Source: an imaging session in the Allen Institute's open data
# A motor cortex neuron loses most of its bursts, and the rewards come back anyway

For five minutes, one neuron in a mouse's motor cortex did what was asked of it. Its bursts pulled a water spout to the mouse's mouth on 22 of 23 trials. Then the bursts became scarce, and at about the same trial the surrounding cells largely stopped responding to the start of each attempt. The mouse failed seven of the next nine trials.

Success then returned, which looks like relearning. Mostly it was not. The experimenter had made the task easier, and small fluctuations now moved the spout. Many of them coincided with a slow wave of activity that lit the whole field about every 1.7 seconds. Only near the end, as the mouse won 15 in a row, did the neuron regain some of its output. This session shows a single neuron fading together with the cortex around it, and how a good score can hide that.

## The circuit and the task

Excitatory neurons in layer 2/3 of primary motor cortex receive input from sensory cortex, thalamus and one another. They pass activity to the deeper cells that project to the brainstem and spinal cord. It is normally hard to say what any one of them contributes to behaviour. A brain-computer interface fixes that by making one cell, the conditioned neuron, the sole cause of an outcome.

Here a six-month-old female mouse sat head-fixed in a tube. Her excitatory neurons made the calcium indicator GCaMP6s, which brightens when a cell fires. A two-photon microscope followed 24 hand-picked cells, 125 micrometres deep, about 19 times a second: the conditioned neuron and 23 neighbours in the same field. Almost four minutes of spontaneous activity were recorded beforehand, followed by 102 trials in 23 minutes.

Each trial began with a tone. Whenever the conditioned neuron's brightness exceeded a threshold, the spout stepped closer, and the brighter the cell, the faster the steps. Steps trailed the cell by about 0.15 seconds. Nine steps within ten seconds brought water within reach. In a preprint on this task, Daie and colleagues (2026) report that conditioned neurons on average doubled their activity within 40 trials, while most other cells changed little.

This session had an addition. Every trial, won or lost, was followed by a pulse of blue light lasting 1 to 4 seconds, during which the microscope was blind. The records do not say what the light was meant to act on, and no trials went without it. Six pulses were apparently also given just before the task.

Below, activity is given as percent above a cell's baseline brightness. A burst is a peak of more than 150%. The shared signal is the median activity of the 23 neighbours. It mixes their common firing with the glow of the surrounding axons and dendrites, called neuropil. All measurements come from this one session.

## The conditioned neuron lost most of its bursts

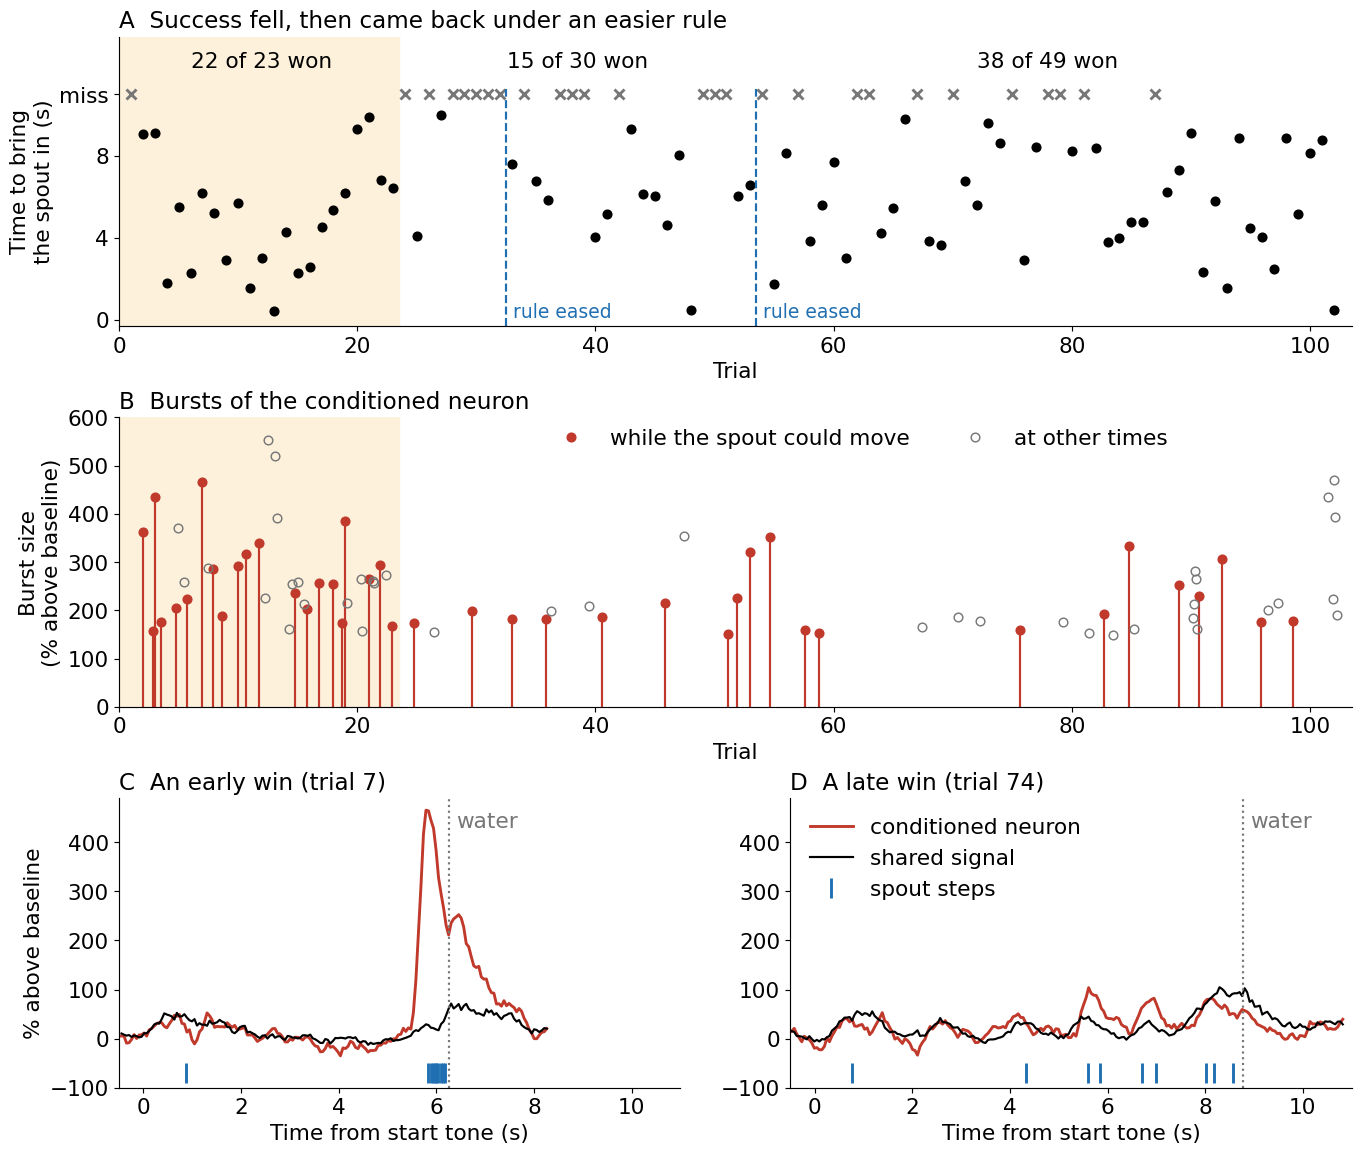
Before the task, the neuron burst 4.3 times a minute. During the first 23 trials it burst 10.5 times a minute while the spout was free to move. The first six trials were already near that rate. In 12 of the 22 early wins, most of the spout's journey came in the final second. Panel C shows an extreme case: the cell stayed quiet for seconds, gave its largest burst of any trial, and brought the spout in about half a second later.

From trial 24 onward the rate was 2.1 a minute, a fivefold fall. Twenty of the 22 early wins contained a burst, but only 18 of the 53 later wins did. The decline probably began before the misses, since wins slowed from a median of 3 seconds in trials 4 to 18 to almost 7 in trials 19 to 23.

The microscope had not simply lost the cell. The typical focal depth changed by less than a micrometre across the three stretches of the session. In the final seconds the neuron produced a burst of 470%, close to its early record of 550%. Its baseline did dim by 13%, against 8% in its neighbours, which could reflect either bleaching or less background activity. Compensating for all of that dimming still leaves a threefold fall, from 8.5 to 2.8 bursts a minute. The likeliest explanation is that an intact neuron was receiving less of the input that had made it burst.

## An easier rule restored most of the success

The mouse won half of trials 24 to 53, and 78% of trials 54 to 102. Over that period the rule changed twice. Around trial 33 the threshold dropped from about 80% to about 60% above baseline. Around trial 54 the spout was made to move slightly faster for a given brightness.

Replaying the neuron's recorded activity through a fixed rule separates the cell's contribution from the experimenter's. With the rules actually in force, such a replay reproduces 92 of the 102 outcomes. With the early rule held constant, the neuron would have produced 1.64 steps a second in the first stretch, 0.60 in the second and 0.64 in the third. Overall, the stretch in which success returned was therefore barely different from the stretch in which it failed. Because the threshold was set in absolute brightness, the dimmer baseline could account for about half of the lost speed.

The final rule demanded little. Activity recorded before the task, scaled down to the cell's later brightness, would have satisfied it in 56% of ten-second periods. The closing streak, however, needed the cell as well. With no further change of rule, wins rose from 18 of 28 in trials 54 to 81 to 20 of the last 21. The neuron's output under the early rule rose from about 0.5 to 0.86 steps a second, partly because its baseline brightened again. It reached 3.5 bursts a minute, which rests on seven bursts and remains far below its opening performance.

## The neighbours quietened at about the same time

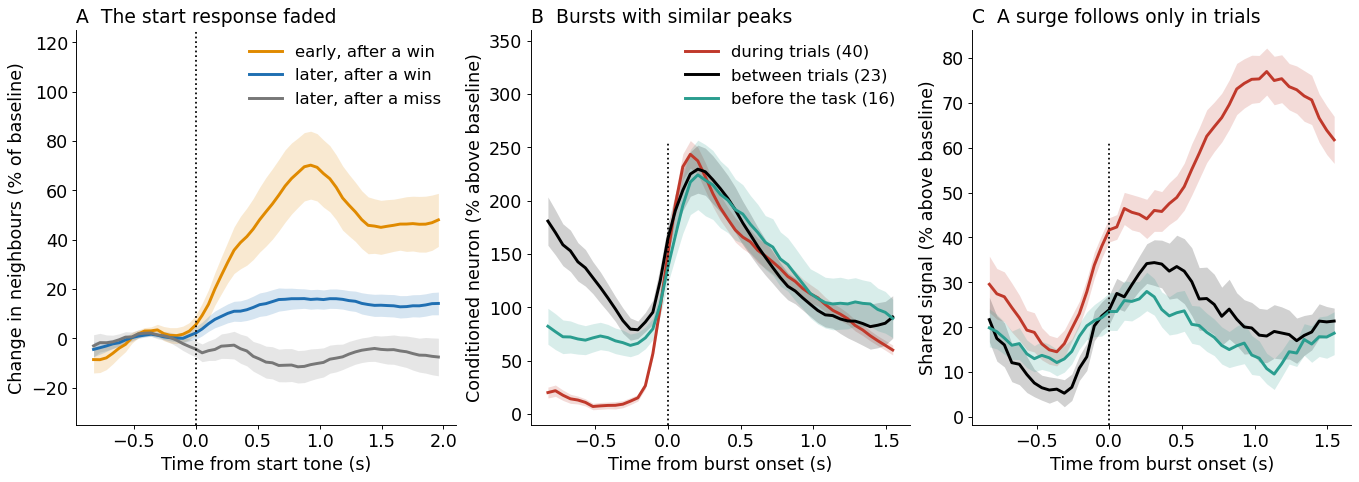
Early on, the start of a trial roused nearly the whole field. Nineteen of the 23 neighbours brightened reliably, beginning within 0.2 seconds of the tone. Over the following second the neighbours rose by an average of 54% of baseline. In later trials the rise was 7%.

Part of this difference reflects what had just happened. After a win, the spout withdraws from the mouth as the next trial begins, which is a stimulus in itself. But even among trials that followed a win, the response fell from 54% to 14% (panel A). After a miss there was no rise at all, so the tone by itself had little hold on these cells late in the session.

The start response and the conditioned neuron's activity both changed most clearly around trial 23, although somewhat earlier trials fit about as well. The neighbours' overall activity did so two trials later. In 21 of 23 neighbours, activity during trials was lower afterwards, typically 64% of its early level. The conditioned neuron fell to 46%. With the dimmer baselines discounted, the falls are milder and similar, to 78% and 73%.

The mouse had not lost interest in water. She collected all 75 rewards, typically licking within about a tenth of a second of the spout's arrival in every stretch. The shared signal still reached 60% around later rewards, compared with 92% early on.

She does seem to have become stiller. Brief jolts of the brain by more than 2.5 micrometres in depth, the only available sign of body movement, fell from 18% to 9% of measurements during trials. During jolts the shared signal doubled, from 27% to 54%. One neighbour, which also had the largest start response, gained about 240 percentage points.

A plausible reading is that the mouse shifted from actively trying to waiting, and that arousal and movement signals reaching layer 2/3 declined with that shift. The conditioned neuron shared the decline without sharing its neighbours' most obvious triggers. It did not brighten at the tone even in early trials, and it hardly changed during jolts within trials (33% against 29%). It may still follow movement of another kind. Jolts went both ways in depth, and the field brightened mainly with the commoner direction. During the rarer kind, mostly outside trials, the conditioned neuron stood at 71% against its usual 35%. A shift of focus could contribute to either effect.

## The neighbours followed the burst's consequences

About a second after the conditioned neuron burst in a trial, the rest of the field surged. This might suggest that the neuron recruits its neighbours through local connections. The session contains a natural test, because the cell also burst when it had no control over the spout.

Bursts reached similar peaks, about 250%, during trials, between trials and before the task (panel B). Yet 0.7 to 1.4 seconds after their onset, the shared signal stood at 73% for the 40 bursts during trials. It was only 20% for the 23 bursts between trials, and 14% for the 16 before the task (panel C). Neither of the last two values exceeds the ordinary level for its period.

Immediate water was not required. Eleven bursts during trials did not complete the spout's journey within that time, and the shared signal still reached 67%.

The surge therefore probably travels through the outside world. The neuron moves the spout, the mouse senses it and prepares to drink, and sensory and movement signals return to motor cortex. The comparison is imperfect, since bursts outside trials tended to come in trains and the mouse may have been in a different state. It also leaves room for strong effects on a few unrecorded partners.

## Bursts and later steps kept time with a slow wave

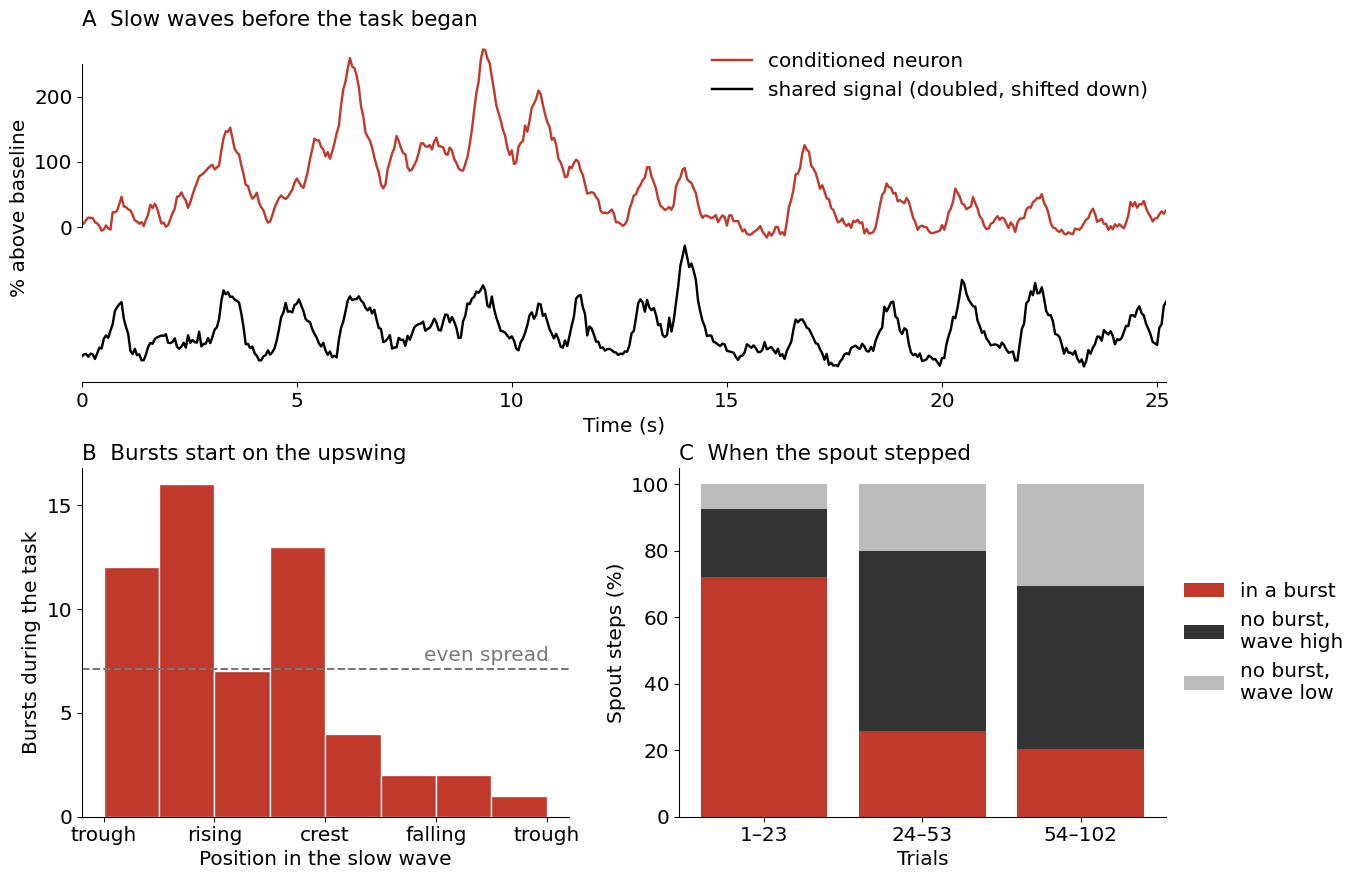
Even before the task, the field brightened and dimmed as a whole. Crests came a median of 1.7 seconds apart, with the middle half of intervals between 1.3 and 2.2 seconds. A typical wave measured 35% of baseline from trough to crest. The rhythm was loose. A preference for about 0.6 cycles a second was clear before the task and less distinct during missed trials. The wave appeared in all 24 cells, each within 0.16 seconds of the group, though some of that is probably shared neuropil glow.

The wave was present before the light pulses began. It was also nearly unrelated to measured brain displacement, with correlations no larger than 0.14.

The conditioned neuron's bursts kept time with it. Of 57 bursts during the task with an uninterrupted view of the wave, 48, or 84%, began on the upswing (panel B). Neuropil glow adding to the cell's signal cannot explain this. When the cell's own activity was shifted in time and the shared glow left in place, the figure was typically 53%, and never exceeded 71% in 500 tries. Before the task, 13 of 16 bursts also began on the upswing. Most neighbours leaned the same way.

Once bursts grew scarce, the wave mattered more for the outcome. In the first 23 trials, 72% of spout steps occurred during a burst. Afterwards only 22% did (panel C). Of the other later steps, 65% fell in the high half of the wave, which occupied 48% of the time. The lowered threshold sat only about three times the single-frame noise above baseline, so a crest plus a little noise could cross it. Small firing events probably contributed too, and cannot be cleanly separated from neuropil here.

The probable mechanism is a common rise and fall of synaptic input that opens brief windows in which a cell can burst. Slow, synchronous activity is a familiar feature of quiet or drowsy cortex. There is another possibility. Steinmetz and colleagues (2017) found brief, widespread epilepsy-like events in some mice of related indicator strains. The waves here are rounded and fill much of each cycle, which argues against such events, but only an electrical recording could settle it.

## The neuron kept bursting when it could not move the spout

The decline was steepest within trials, but was not confined to them. Outside trials, bursts fell from about 10 to 5 a minute. In a one-second window beginning 1.25 seconds after each light pulse, always before the next tone, the neuron's average activity also halved, from 75% to 36%. Yet in that window it still burst about 13 times a minute after trial 23. That figure, 16 bursts in 74 seconds, is six times its rate during the trials of the same period.

The rest of the field was subdued at those moments, with the shared signal at 16% against 28% during trials. The conditioned neuron was the only one of the 24 cells whose average activity was higher in that window. The effect came from a minority of pauses, 16 of 79, and the typical pause was no more active than the typical trial. A new trial waited for the cell to fall quiet, so these bursts could hold up the task, and active spells tended to be kept out of trials.

So the cell remained able to burst, and often did so just when bursting could not move the spout. It might rebound after the light, although longer pulses were not followed by more activity (correlation 0.01), and none of the six pulses before the task drew a burst in that window. It might instead be released from inhibition when the surrounding network relaxes. Both are guesses, and because every pause contained light, they cannot be told apart.

## Two cells had their own moments after the reward

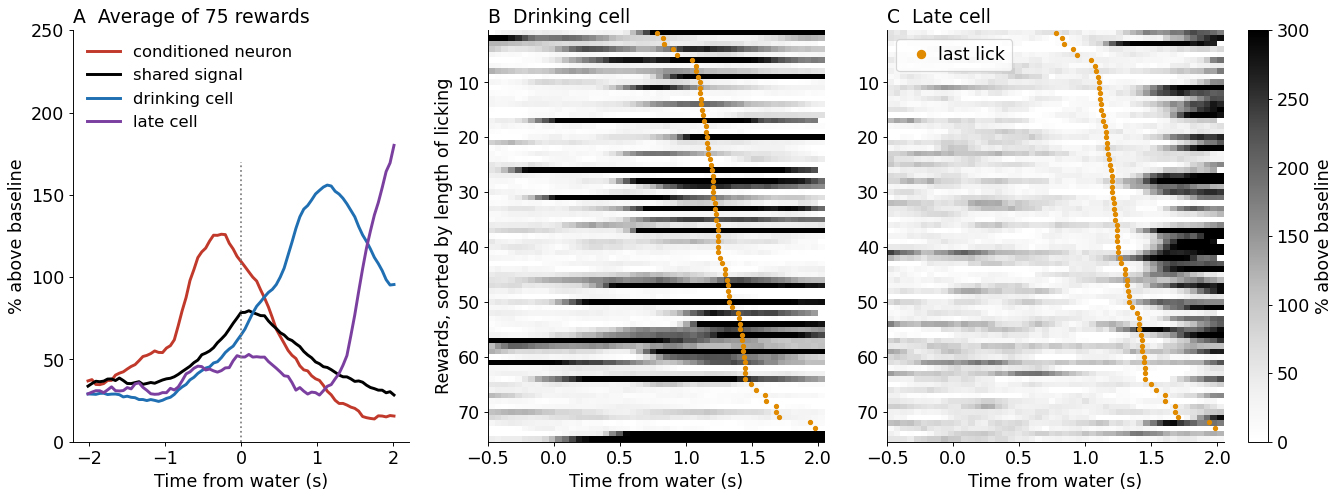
Most cells told much the same story around a reward. The conditioned neuron peaked about a quarter of a second before water, as the rule makes almost inevitable, and most neighbours peaked just after it. Twenty-two of the 24 cells were brighter than usual in the following second. Once the shared signal was discounted, however, 14 showed no reliable increase of their own at the tone, the approach or the reward. The widespread response to reward is largely one common signal, which could be neuropil glow or many cells firing together.

Two cells stood apart. A drinking cell was the least tied to the shared signal of all 24. It burst after 33 of the 75 rewards, with peaks from 150% to 800% and a median near 420%. Thirty of its 52 bursts came in the roughly two seconds after water, which made up only 15% of the observed time. The mouse licked after every reward, so licking alone does not determine when this cell fires, and nine times it was already bursting before the water came. It may be a high-threshold cell receiving input from the mouth, or one tied to a movement made on only some trials.

A late cell switched on about 1.6 seconds after water, as the rest of the field was fading. It did so after 49 of 75 rewards, compared with 5 of 27 misses in the equivalent period before the light. Licking usually ended at 1.2 seconds, so the cell looks like a signal that licking has stopped. Its onset did not track the last lick from trial to trial (correlation −0.14), and was more tightly tied to the water. But the light hid anything after about two seconds, and the cell was seen after only 5 of the 14 longest bouts, so that link remains possible. Swallowing, or a change of posture after drinking, would also fit. Both cells kept responding to the end of the session, so the decline spared these reward-related responses.

## What remains open

The measurements show a conditioned neuron losing most of its bursts as the local network became less responsive, followed by a return of rewards that, until near the end, owed more to the rule than to the cell. They do not show why the network changed, or that its change caused the neuron's.

A spontaneous drop in effort or arousal is the simplest candidate. The blue light is another. Hattori and colleagues (2023) used pulses of similar length between trials to activate an inhibitor of synaptic plasticity in frontal cortex. This mouse had received two brain injections of unrecorded content, so a comparable manipulation is conceivable, but nothing here establishes one. A session without light, with the pupil and body tracked, would help to separate a change in the animal's state from an effect of the light.

